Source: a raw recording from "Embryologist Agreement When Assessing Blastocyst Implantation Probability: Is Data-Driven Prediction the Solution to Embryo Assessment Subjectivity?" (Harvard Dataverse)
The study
Each recording follows one human IVF embryo in an incubator microwell. The deposit's spreadsheets show that embryologists and a computer model graded the videos for implantation probability, and that three embryologists gave morphology scores. There are no treatment or control groups.

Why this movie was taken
It is one recording of many, collected as material for grading and not chosen for any particular event, so it may be uneventful. This embryo's grade and outcome are not given. One living embryo is seen in label-free transmitted light (grey) at one focal plane, with no fluorescent marker; the large ring is the wall of the well. The incubator is EmbryoScope-type (inferred). There are 479 frames, about 15.1 min apart with slightly uneven spacing, from 1.0 h to 120.9 h on the instrument's clock (zero inferred to be insemination); frame 100 = 25.9 h, 200 = 50.9 h, 300 = 75.9 h, 400 = 101.1 h. Pixel size, insemination method and culture conditions are unknown; no stimulus is recorded. Made from compressed video, shrunk to 360 px, labels blanked, no registration; out-of-focus parts cannot be followed. Abrupt whole-field changes of position, focus or brightness are probably from the instrument or dish handling.

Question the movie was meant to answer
What visible changes does this embryo go through over about five days in culture, and when does each occur?

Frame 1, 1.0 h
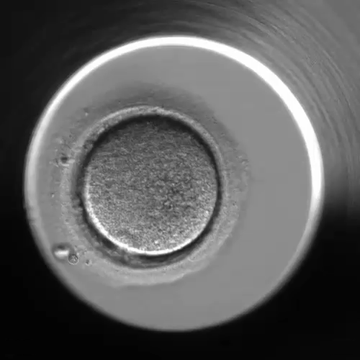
The subject is a single human egg about one hour after presumed insemination, still one large round cell packed with mitochondria, vesicles and stored maternal RNA and protein. That cargo probably gives the cytoplasm its fine, even grain. Around the cell lies the zona pellucida, a glycoprotein coat that keeps later blastomeres together, separated from the egg membrane by a narrow perivitelline space. The small round bodies and ragged material outside the zona are probably leftover cumulus cells and matrix. An egg this bare so early suggests ICSI, though the method is not recorded.

In human eggs generally, sperm-triggered calcium oscillations release the meiosis II arrest, a second polar body is extruded within a few hours, and two pronuclei form and later break down before first cleavage at roughly a day. Maternal stores drive the early divisions until the embryonic genome takes over around the four- to eight-cell stage; compaction and a fluid-filled blastocyst follow. The movie tests which of these steps this embryo reaches, and when.

For now, no pronuclei or cleavage furrow are visible, and I cannot confidently identify a polar body in this focal plane. The cell looks intact, but this frame alone cannot show that it has been fertilized.

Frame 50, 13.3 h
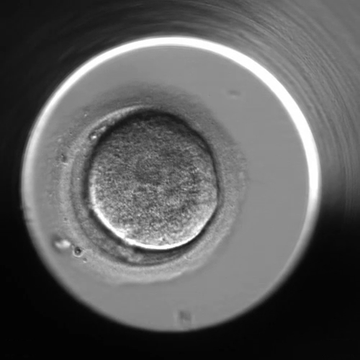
The egg has probably left meiosis and entered the pronuclear stage. A faint round area with smoother texture emerges in the central cytoplasm by about 7 h and is still discernible, off and on, at 13.3 h. Its timing and place fit a pronucleus, where a nuclear envelope re-forms around decondensing sperm or egg chromosomes and excludes the granular organelles. I can make out only one with any confidence. A second may overlap it or lie out of focus, so normal two-pronuclear fertilization is not shown.

The cell also draws in slightly, widening the perivitelline space on the side facing the outer debris, and its opposite margin flattens from about 9 h. This probably reflects cortical actomyosin remodelling and some fluid loss after activation. Small refractile bodies become clear in that space from about 5 h; they could be polar-body material or fragments, but I saw no extrusion. No cleavage furrow has formed, as expected while DNA replication would be under way.

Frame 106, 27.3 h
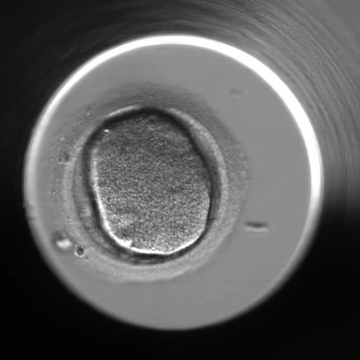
The zygote has probably gone from the pronuclear stage into its first mitosis. The smooth central area sharpens from 18.1 h, and by 20.3 to 22.6 h two faint rounded areas lie next to each other with a dark band at their junction. They are best read as apposed pronuclei, which strengthens the case for two-pronuclear fertilization, although their outlines are weak.

Both areas are still discernible at 24.8 to 25.1 h, fade at 25.3 h and are gone by 25.6 h, leaving the cytoplasm evenly granular. Loss within about half an hour fits breakdown of both nuclear envelopes as CDK1 becomes active, letting organelles mix into the former nuclear space while a spindle gathers the parental chromosomes. A shift in focus could also hide them, but their disappearance together just before the cell changes shape argues against it.

That shape change follows at once: from 25.9 h the cell lengthens and its sides flatten, and its length-to-width ratio rises from about 1.06 at 25.6 h to about 1.2 by 27.1 h, opening perivitelline space where it had lain against the zona. Spindle elongation and cortical actomyosin tension before cytokinesis probably drive this, but no furrow divides the cell yet.

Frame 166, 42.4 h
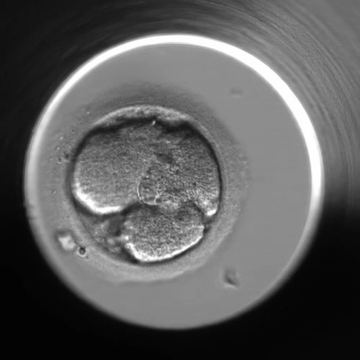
The embryo completes its first cleavage, spends a long interphase as two cells, then enters the second round. A shallow furrow indents the zygote at 27.8 to 28.1 h and an actomyosin ring has split it into two similar-sized blastomeres by 28.3 h, about three hours after the pronuclei faded; this strongly supports reading that fading as envelope breakdown before mitosis. Small bodies cluster at the cleft and in the perivitelline space, probably fragments or polar-body material.

The daughters start out rounded and overlapping, but between about 30 and 32.4 h they flatten together along a broad contact, probably as mitotic cortical tension relaxes and adhesion spreads. They stay two through 41.1 h, with no overall growth, while they presumably replicate DNA using maternal supplies.

The second round then starts abruptly: by 41.4 h a new boundary crosses the daughter farther from the outer debris, cutting it in two within one frame interval, and its surfaces turn ragged through 41.9 h as cytokinesis finishes. Its sister is still whole at 42.4 h, so the embryo has three cells and its cycles are out of step. Small rounded outlines appear between the cells from 41.9 h; they may be fragments pinched off at the furrow or overlapping membranes.

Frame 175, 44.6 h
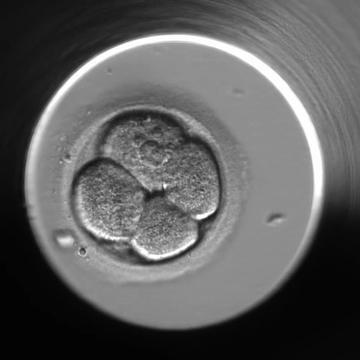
The embryo completes its second round of cleavage and reaches four cells. The blastomere that still looked large at 42.4 h is cut in two by 42.6 h, supporting the earlier reading that the sisters were out of step. Its actomyosin ring therefore closed the furrow rapidly, within about one frame interval, leaving a ragged, folded surface on the new upper daughter. That surface is still wrinkled at 43.1 h but smoother and rounder by 43.6 h, probably as the cortex relaxes and excess membrane is taken up.

A slower settling follows. The daughter nearest the outer debris shifts against the lower blastomere, and by 44.6 h all four border a small central gap, with clefts still deep. This is adhesive repacking rather than compaction.

The rounded outlines first seen between the cells now overlie the upper blastomere. Their movement and multiple sizes favour fragments, although a re-forming nucleus could contribute to the largest.

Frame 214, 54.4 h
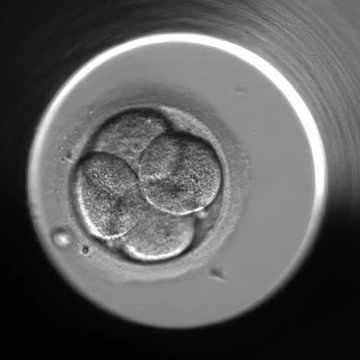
The embryo holds at four cells for the whole interval, in a long interphase during which it presumably replicates DNA. In human embryos generally, the major activation of the embryonic genome begins around this stage, but that cannot be seen here. No furrow forms, so the third round of cleavage has not begun.

Meanwhile the blastomeres repack. By 49.7 h the two side cells partly overlie the upper and lower ones, whose edges show through them as dark bands, and between 51.2 and 52.7 h the central gap closes as the side cells meet. The upper and lower cells lose sharpness, so the four probably approach a tetrahedral arrangement, which maximizes adhesive contact within the zona. Deep clefts still argue against compaction. The right-hand cell looks rounder at 54.4 h, possibly because cortical tension is rising before mitosis.

The largest round body slides to the central cleft by 46.2 to 47.9 h, then disappears from view. This favours a fragment over a nucleus; it is probably hidden between the cells, though resorption is possible.

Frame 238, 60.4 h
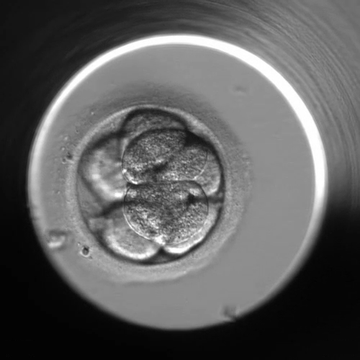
The embryo passes through most of its third round of cleavage and goes from four cells to at least seven, probably eight, by 60.4 h. The blastomere farthest from the outer debris divides first, furrowing from 55.9 h and separating by 56.4 h, which supports the earlier reading of its rounding as preparation for mitosis. The lower blastomere probably follows: it lengthens along the zona at 56.7 h, and at 56.9 h a dark cleft separates two pale halves. The daughters then stack over one another through 58.4 h, so fewer outlines show than cells are probably present.

A faster burst follows. By 59.4 h several smaller profiles occupy the upper part of the embryo, where the upper blastomere has probably divided, and the debris-side blastomere pinches into two lobes. By 59.7 h a rounded cell about three quarters as wide as that blastomere lies against the zona, as expected when volume is halved, with a pale lobe beside it that is probably the sister sinking out of focus. Overlapping edges can still mimic furrows, so the total is not certain.

The staggered divisions, spread over about four hours, show that the cells' cycles remain out of step. The embryo partitions its existing cytoplasm without overall growth, and deep clefts show that compaction has not begun.

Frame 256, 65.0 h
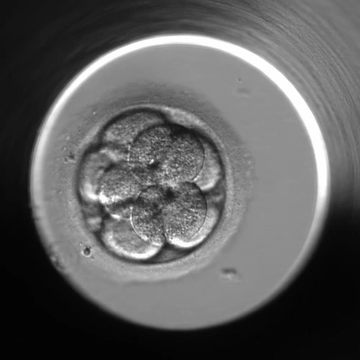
The embryo has probably finished its third round of cleavage and settles at about eight cells. The rounded debris-side daughter has tipped out of focus by 60.4 h. Between 61.2 and 62.7 h its pale outline spreads toward the zona, and a granular cell emerges on its inner side; by 65.0 h the two outlines are distinct. This is most simply its sister returning to the focal plane, since the parent blastomere had already shrunk to daughter size before 60.4 h and no new furrow forms here.

The fast phase ends by about 62.7 h. The upper peripheral cell has slid along the zona toward the debris side and the central cells have narrowed and shifted, probably as daughters relax after mitosis and re-form adhesive contacts. Afterward the cells adjust only slightly, consistent with a new interphase. Small bodies, probably fragments, become visible in the debris-side cleft from 61.2 h. Outlines remain scalloped, so compaction has not begun; overlap prevents an exact count.

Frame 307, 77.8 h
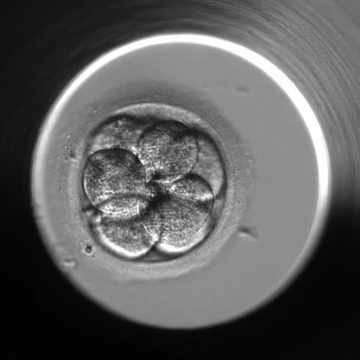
The embryo spends most of this interval in a long interphase at about eight cells, changing contacts more than cell number. Between 67.2 and 69.2 h the granular inner cell on the debris side moves out against the zona and rounds up, hiding the outer outline it used to overlap. The two therefore lie stacked at different depths, as sisters already separated by the third round would, and only the nearer one stays in focus.

Slow repacking follows through 75.7 h, as a new edge appears between the upper and lower central cells from 73.5 h. The faster phase comes last: by 77.8 h a narrow, lens-shaped profile lies beneath the debris-side cell and a smaller rounded one caps the lower cell opposite. The fourth round of cleavage may have begun, but I see no furrow and still count only about eight outlines, so overlap is equally possible. The upper outer cells now follow the zona more smoothly, perhaps an early increase in adhesion, but the lower clefts stay deep and compaction is not established.

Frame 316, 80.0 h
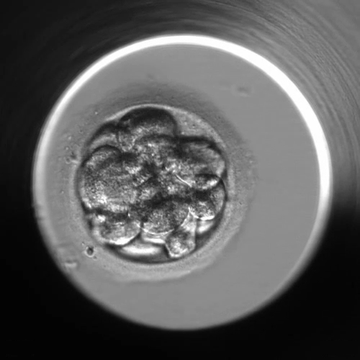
The embryo enters its fourth round of cleavage, moving from about eight cells to probably ten or more within roughly two hours, which supports the tentative reading at 77.8 h. The lower half goes first: by 78.5 h a rounded cell overlies the two lower ones, and at 78.8 h those lose their smooth outlines, with ragged surfaces that fit cortical contraction during cytokinesis. By 79.3 h several smaller profiles occupy that region. The upper blastomere stays large until then, its inner margin turning irregular, and by 79.8 h a cap against the zona and smaller profiles replace it, so it has probably divided within about half an hour. The debris-side cell still looks large at 80.0 h, so cycles remain staggered.

Space opens along the lower zona, where a small angular cell seems stretched between its neighbours and the coat, probably by adhesion; it could instead be a large fragment. Stacking prevents an exact count. The outline is still lobed, so compaction is not established.

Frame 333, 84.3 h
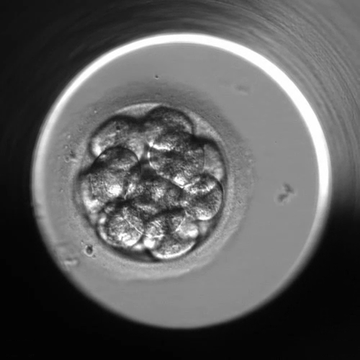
The embryo carries on with its fourth round of cleavage, and the late debris-side blastomere is now the one dividing. It stays broad and smooth through 81.5 h, turns rough at 81.8 h, and at 82.0 h a deep constriction separates a rounded cap from a granular lower part. The two lobes overlap again at 82.3 h as the cell draws away from its central neighbours, then read as two profiles from 82.8 h, with a smooth rounded cap over a granular cell by 83.5 h. Surface ruffling and constriction within half an hour fit cytokinesis, leaving two stacked daughters, although stacking hides the last part of the furrow.

Elsewhere, recent daughters seem to relax and re-form contacts. The two upper cells round out on either side of a cleft that persists from 81.5 h, which supports their earlier division. The angular piece at the lower zona flattens along the coat by 80.8 h, then becomes a broader, rounded profile, which favours a cell over a fragment.

Rearrangement slows after 83.5 h. At least ten to twelve cells are probably present, but stacking hides the total. Deep clefts show that compaction still has not taken hold.

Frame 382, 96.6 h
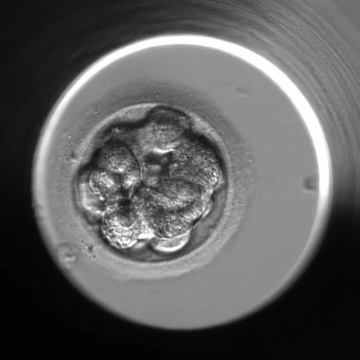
The embryo begins compacting, but unevenly. Through 90.3 h the blastomeres keep separate, rounded outlines and mostly repack. The debris-side cell keeps its cap, with a sharp line where the two profiles overlap, which strengthens the reading of two stacked daughters.

Compaction starts on the side away from the debris. From about 92.6 h the boundaries among the central and lower cells there soften; the large upper cell on that side is still round at 94.1 h, yet by 94.6 h it has merged with them into one granular mass. By 96.6 h the mass has pulled inward, opening perivitelline space along the lower margin opposite the debris. In mammalian embryos, E-cadherin adhesion and actomyosin tension on the contact-free cortex drive such compaction; both are probably acting here.

The debris-side cells still have distinct outlines and clefts, so compaction is partial. The upper outer cell on that side flattens and sinks from 92.6 h, perhaps spreading over its neighbours or leaving focus. A pale lower cell stays at the margin and may be excluded. The dark central gap is old intercellular space, not evidence of a blastocoel.

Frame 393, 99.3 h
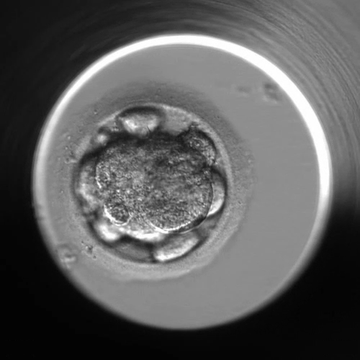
The embryo completes the main phase of compaction and forms a morula, leaving several cells or fragments outside it. The fast phase comes first: the central gap closes by 97.1 h, which confirms it was intercellular space, and the clefts among the late-compacting cells fade over the next half hour or so. By 97.8 h nearly all the cells form one granular mass, because adhesion has probably spread along their contacts and flattened them until individual borders no longer show.

From 98.3 h the mass draws inward and becomes smoother and rounder, widening the perivitelline space, as expected if surface actomyosin keeps contracting. This exposes bodies at its margin. The pale lower one, suspected of exclusion at 96.6 h, separates toward the zona by 98.8 h; another stands clear above by 99.3 h, and a granular cell sits on the upper shoulder. They are probably weakly adhesive blastomeres or large fragments, and some may yet be incorporated. No blastocoel is visible.

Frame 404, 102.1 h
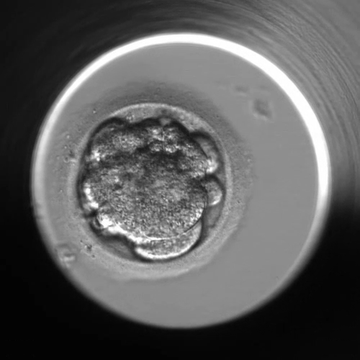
The morula does not stay a smooth ball: it reorganises, and its upper side becomes lobed and granular again. Change is modest until about 100.3 h. The upper body, separated from the mass at 99.3 h, then leans against it by 101.1 h, and by 101.6 h the two look continuous. By 102.1 h a row of granular lobes fills perivitelline space that was open above. The upper cells may be rejoining through new adhesive contacts, which would support the earlier suggestion that some excluded bodies could be incorporated. Partial loosening of compaction, or the mass rolling within the zona and bringing other cells into focus, would look similar.

The granular shoulder cell recedes by 100.8 h and a paler, smooth profile takes its place. A small round body at the lower margin stands out from 100.8 h, then is largely obscured by 102.1 h. The lower pale body stays beside the mass, apparently still outside it. The 99.3 h claim that the main phase of compaction was complete was therefore too firm. No furrow or blastocoel is visible.

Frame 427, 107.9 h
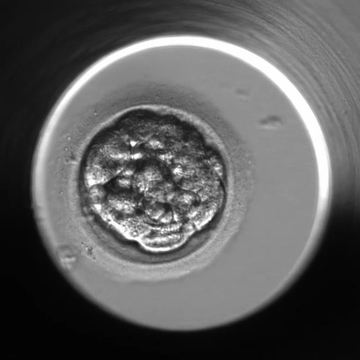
The morula finishes recompacting, then probably begins to cavitate. A lobe stands beside a deep notch on the upper side at 103.1 h. By 104.1 h it has sunk into a smoother, evenly granular mass, so any loosening around 102.1 h was brief and the upper cells have probably been incorporated.

From 105.8 h fine edges break up that even texture. By 106.9 h dark clefts appear, and by 107.9 h many rounded profiles and small pockets fill the interior while the embryo's upper margin and the side away from the debris move out toward the zona. The space beneath the embryo widens meanwhile, so part of this is displacement and net swelling is still small. Gaps opening throughout the interior favour fluid entry over simple decompaction, though cells pulling apart could contribute. In mammalian embryos, outer trophectoderm cells pump sodium inward with Na/K-ATPase, water follows, and tight junctions retain it; that is probably starting here.

No single blastocoel or distinct inner cell mass is visible. The bodies on the side away from the debris are pressed against the zona and overlapped, whereas the lower pale body still protrudes, apparently flatter and unincorporated.

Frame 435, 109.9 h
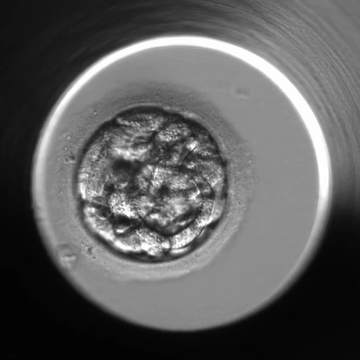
The embryo turns scattered fluid pockets into larger cavities and becomes an early blastocyst, which supports the reading of fluid entry at 107.9 h. Rounded profiles still crowd the interior at 108.1 h. By 108.6 h a smooth, cell-poor space opens in the upper debris-side half, crossed by thin edges that are probably stretched cells or contacts. It persists and reshapes through 109.6 h, probably as ion-driven water intake and hydraulic pressure pry cells apart and small pockets merge. Granular cells line the zona beside it, fitting early trophectoderm.

Expansion is fastest after 109.1 h: a flattened cell stands out along the lower margin away from the debris by 109.6 h, and by 109.9 h a curved inner boundary separates peripheral cells from the interior while the embryo nearly fills the lower perivitelline space. The lower pale body has merged with the outline, either incorporated or pressed flat.

The central granular cells may include future inner cell mass, but none is distinct, and the zona is not clearly thinner.

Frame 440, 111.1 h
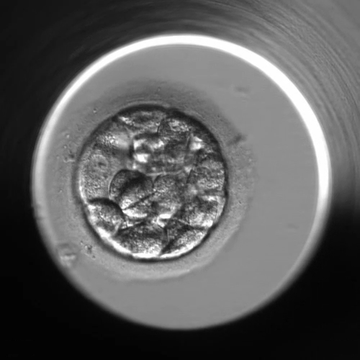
The embryo is still rearranging its fluid pockets rather than enlarging one stable blastocoel. A compartment in the lower interior has a smooth, arched rim by 110.1 h, then shrinks through 110.6 and 110.9 h and is gone by 111.1 h, with granular cells in its place. Small round vesicle-like profiles come and go above it, and by 111.1 h a bright, angular pocket lies there. The embryo's diameter barely changes, so fluid probably moves between pockets rather than escaping in a collapse, although cells or pockets shifting in depth could look the same. The curved boundary I noted at 109.9 h was therefore probably the edge of a transient pocket, not a lasting blastocoel wall.

Cells at the rim now show clearer borders and press broadly against the zona, and a lower debris-side cell bulges inward by 110.9 h. Beside the upper pocket, a pale, broad debris-side cell shows a probable nucleus with a nucleolus from about 110.4 h, fitting an interphase trophectoderm cell. An inner cell mass is still not distinct.

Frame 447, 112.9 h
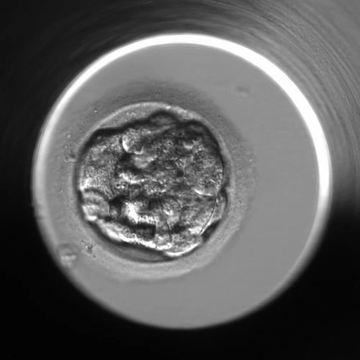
The early blastocyst keeps taking in fluid for over an hour, then partly collapses within one frame interval. From 111.4 to 112.6 h its outline grows by a few percent and presses the zona outward, the pale debris-side cell broadens and its nucleus becomes harder to see, the lower debris-side cell that bulged inward is thinned to a wedge against the zona, and fine taut edges cross the opposite side. Continued ion-driven fluid entry probably stretches these cells. A small rounded cell appears beside the wedge by 112.4 h, but I see no furrow to show division.

Between 112.6 and 112.9 h the outer layer buckles inward, opening perivitelline space above and along the lower debris side, while the interior turns dense and granular. The embryo's projected area drops by about 15%, which implies roughly a fifth to a quarter of its volume, and the zona springs back by a smaller amount, as an elastic coat would once pressure falls. Fluid probably escaped through a transient break in tight junctions, perhaps aided by actomyosin contraction; such collapses are often reversible in human blastocysts.

The pale region narrows too but keeps its fine-grained texture, which fits a broad trophectoderm cell released from stretch rather than an emptied fluid space.

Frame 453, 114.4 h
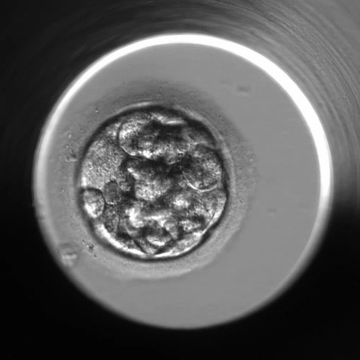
The early blastocyst re-expands, showing that the collapse at 112.9 h was reversible and that its outer epithelium can still hold fluid. Refilling starts within one frame: the lower perivitelline gap narrows by 113.1 h and is nearly closed by 113.6 h, while the buckled upper margin rounds out more slowly and meets the zona by about 114.1 to 114.4 h. Loss within about 15 minutes and recovery over more than an hour fit a brief leak, then resealed tight junctions and steady Na/K-ATPase-driven water entry, although relaxing actomyosin tension could help. The outline is still a little smaller than just before the collapse.

Inside, fluid probably reopens cell contacts: from 113.6 h clefts sharpen around an upper granular group, a central group and a rounded cell opposite the debris. The pale debris-side cell widens again with an evenly fine-grained surface, as a trophectoderm cell stretched by refilling would. Beside the wedge-shaped cell, now rounder, a small dark body clears by 113.9 h, either a small cell or a fragment. Fluid remains divided among compartments, with no distinct inner cell mass or clear zona thinning.

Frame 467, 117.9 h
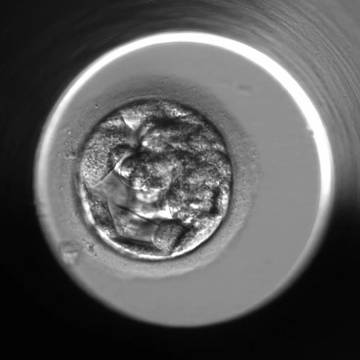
The blastocyst briefly loses volume again, then refills and gathers much of its fluid into a larger cavity. By 114.6 h, within one frame interval, its margin has pulled away from the zona on the upper side and opposite the debris. This retreat is smaller than at 112.9 h, only a few percent of projected area, and the margin meets the zona again by about 116.6 to 117 h. A minor junctional leak or contraction followed by renewed Na/K-ATPase-driven water entry would explain a loss this fast and a recovery of two hours.

From 116.1 h, smooth space opens on the lower debris side and grows through 117.9 h, now bounded by straight, taut edges. The rounded wedge cell there has flattened against the zona, fitting trophectoderm stretched by fluid pressure. The embryo ends wider than at 114.4 h, so this is net expansion rather than just fluid shifting between pockets.

Granular cells are displaced toward the centre and the side opposite the debris. This group may include inner cell mass, but it remains broad and loose. A granular cell at the lower margin looks rounded at 117.9 h; no division is visible.

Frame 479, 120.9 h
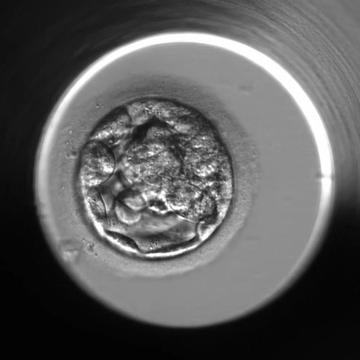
The blastocyst expands further, collapses for a third time, and is refilling when the recording ends. Until 119.4 h its main cavity enlarges, the lower granular cell flattens against the zona, and the embryo, about a tenth wider than at 109.9 h, stretches the zona outward and thins it slightly, all consistent with continued ion-driven water entry. Meanwhile the pale debris-side cell becomes a sharply outlined, evenly granular body bulging into the fluid, with no nucleus visible, as a cell rounding for mitosis might.

Between 119.4 and 119.7 h the embryo shrinks abruptly, its upper debris-side margin pulls in, the stretched zona recoils, and cells crowd the cavity. The large cell is still a single mass at 119.7 h but has lost its outline by 119.9 h; by 120.9 h a flatter cell and a rounded one occupy its place. It may have divided, although I see no furrow, and any division visible here follows the volume loss. In mouse blastocysts, trophectoderm mitosis can loosen tight junctions and trigger collapse, so rounding before the leak is a possible link.

Fluid space reopens below by 120.4 h and the margin rounds out by 120.9 h. The central granular group remains broad, without a distinct inner cell mass, and I see no hatching.

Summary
A human embryo first subdivides stored egg cytoplasm, then uses adhesion, cortical tension and probably ion-driven fluid transport to build a blastocyst. This egg probably formed two apposed pronuclei, seen best from 20.3 to 22.6 h, lost them between 25.1 and 25.6 h and was two cells at 28.3 h. It had three cells at 41.4 h and four at 42.6 h, held there through 54.4 h, then divided out of step from 56.4 h to about eight by roughly 60 h. A fourth round began around 78 h, leaving at least ten to twelve cells at 84.3 h.

Compaction started about 92.6 h on one side, the side away from the debris, and formed a granular morula by 97.8 h, with a brief loosening near 102 h that reversed by 104.1 h. Internal pockets from 106.9 h mark probable cavitation, with clear expansion from 107.9 to 109.9 h. Fluid shifted among pockets, then gathered into a larger cavity from 116.1 h, interrupted by abrupt volume losses at 112.9, 114.6 and 119.7 h. At its widest, 119.4 h, the embryo stretched its zona; it ended refilling, slightly wider than at 109.9 h, without a distinct inner cell mass or hatching.

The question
The movie answers this partly. The sequence is clear: one cell (1.0 h), two (28.3 h), three (41.4 h), four (42.6 h; still four at 54.4 h), about eight (roughly 60 h), further cleavage (78 to 84 h), compaction (92.6 to 99.3 h, completed again by 104.1 h), cavitation (from about 106.9 h) and an early blastocyst that collapses and refills (109.9 to 120.9 h). The pronuclear fading, the first divisions and the three volume losses are timed to within a frame or two.

Polar bodies, cell counts beyond four and the onset of cavitation are uncertain because of overlap and the single focal plane, and two pronuclei are probable rather than certain. Genome activation and lineage identity are invisible, and viability cannot be judged.

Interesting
1. The blastocyst loses volume three times, each within one frame interval, and starts refilling each time. The largest loss, at 112.9 h, is about 15% of projected area and takes over an hour to recover, suggesting brief junctional leaks followed by pumping. I am confident of the shrinkage, but not its cause. Membrane and tight-junction reporters, a fluid tracer and Na/K-ATPase inhibition in donated research embryos could separate leakage, contraction and pumping.

2. A large debris-side cell with a visible nucleus at about 110.4 to 111.1 h becomes rounded and evenly granular before the third collapse, is still single just after it, and is then replaced by a flatter and a rounded cell. Mitotic rounding may have loosened the epithelium, but I saw no furrow, so confidence is low. Three-dimensional imaging of chromatin and junctions at one-minute intervals would show whether mitotic entry precedes leakage.

3. Bodies outside the compacting mass later seem to rejoin it. They may be slow-adhering blastomeres rather than discarded fragments. I am moderately confident for the upper ones, less so for the lower pale body. Nuclear and membrane labelling with lineage tracing would test whether they are nucleated, incorporated and assigned to trophectoderm or inner cell mass.

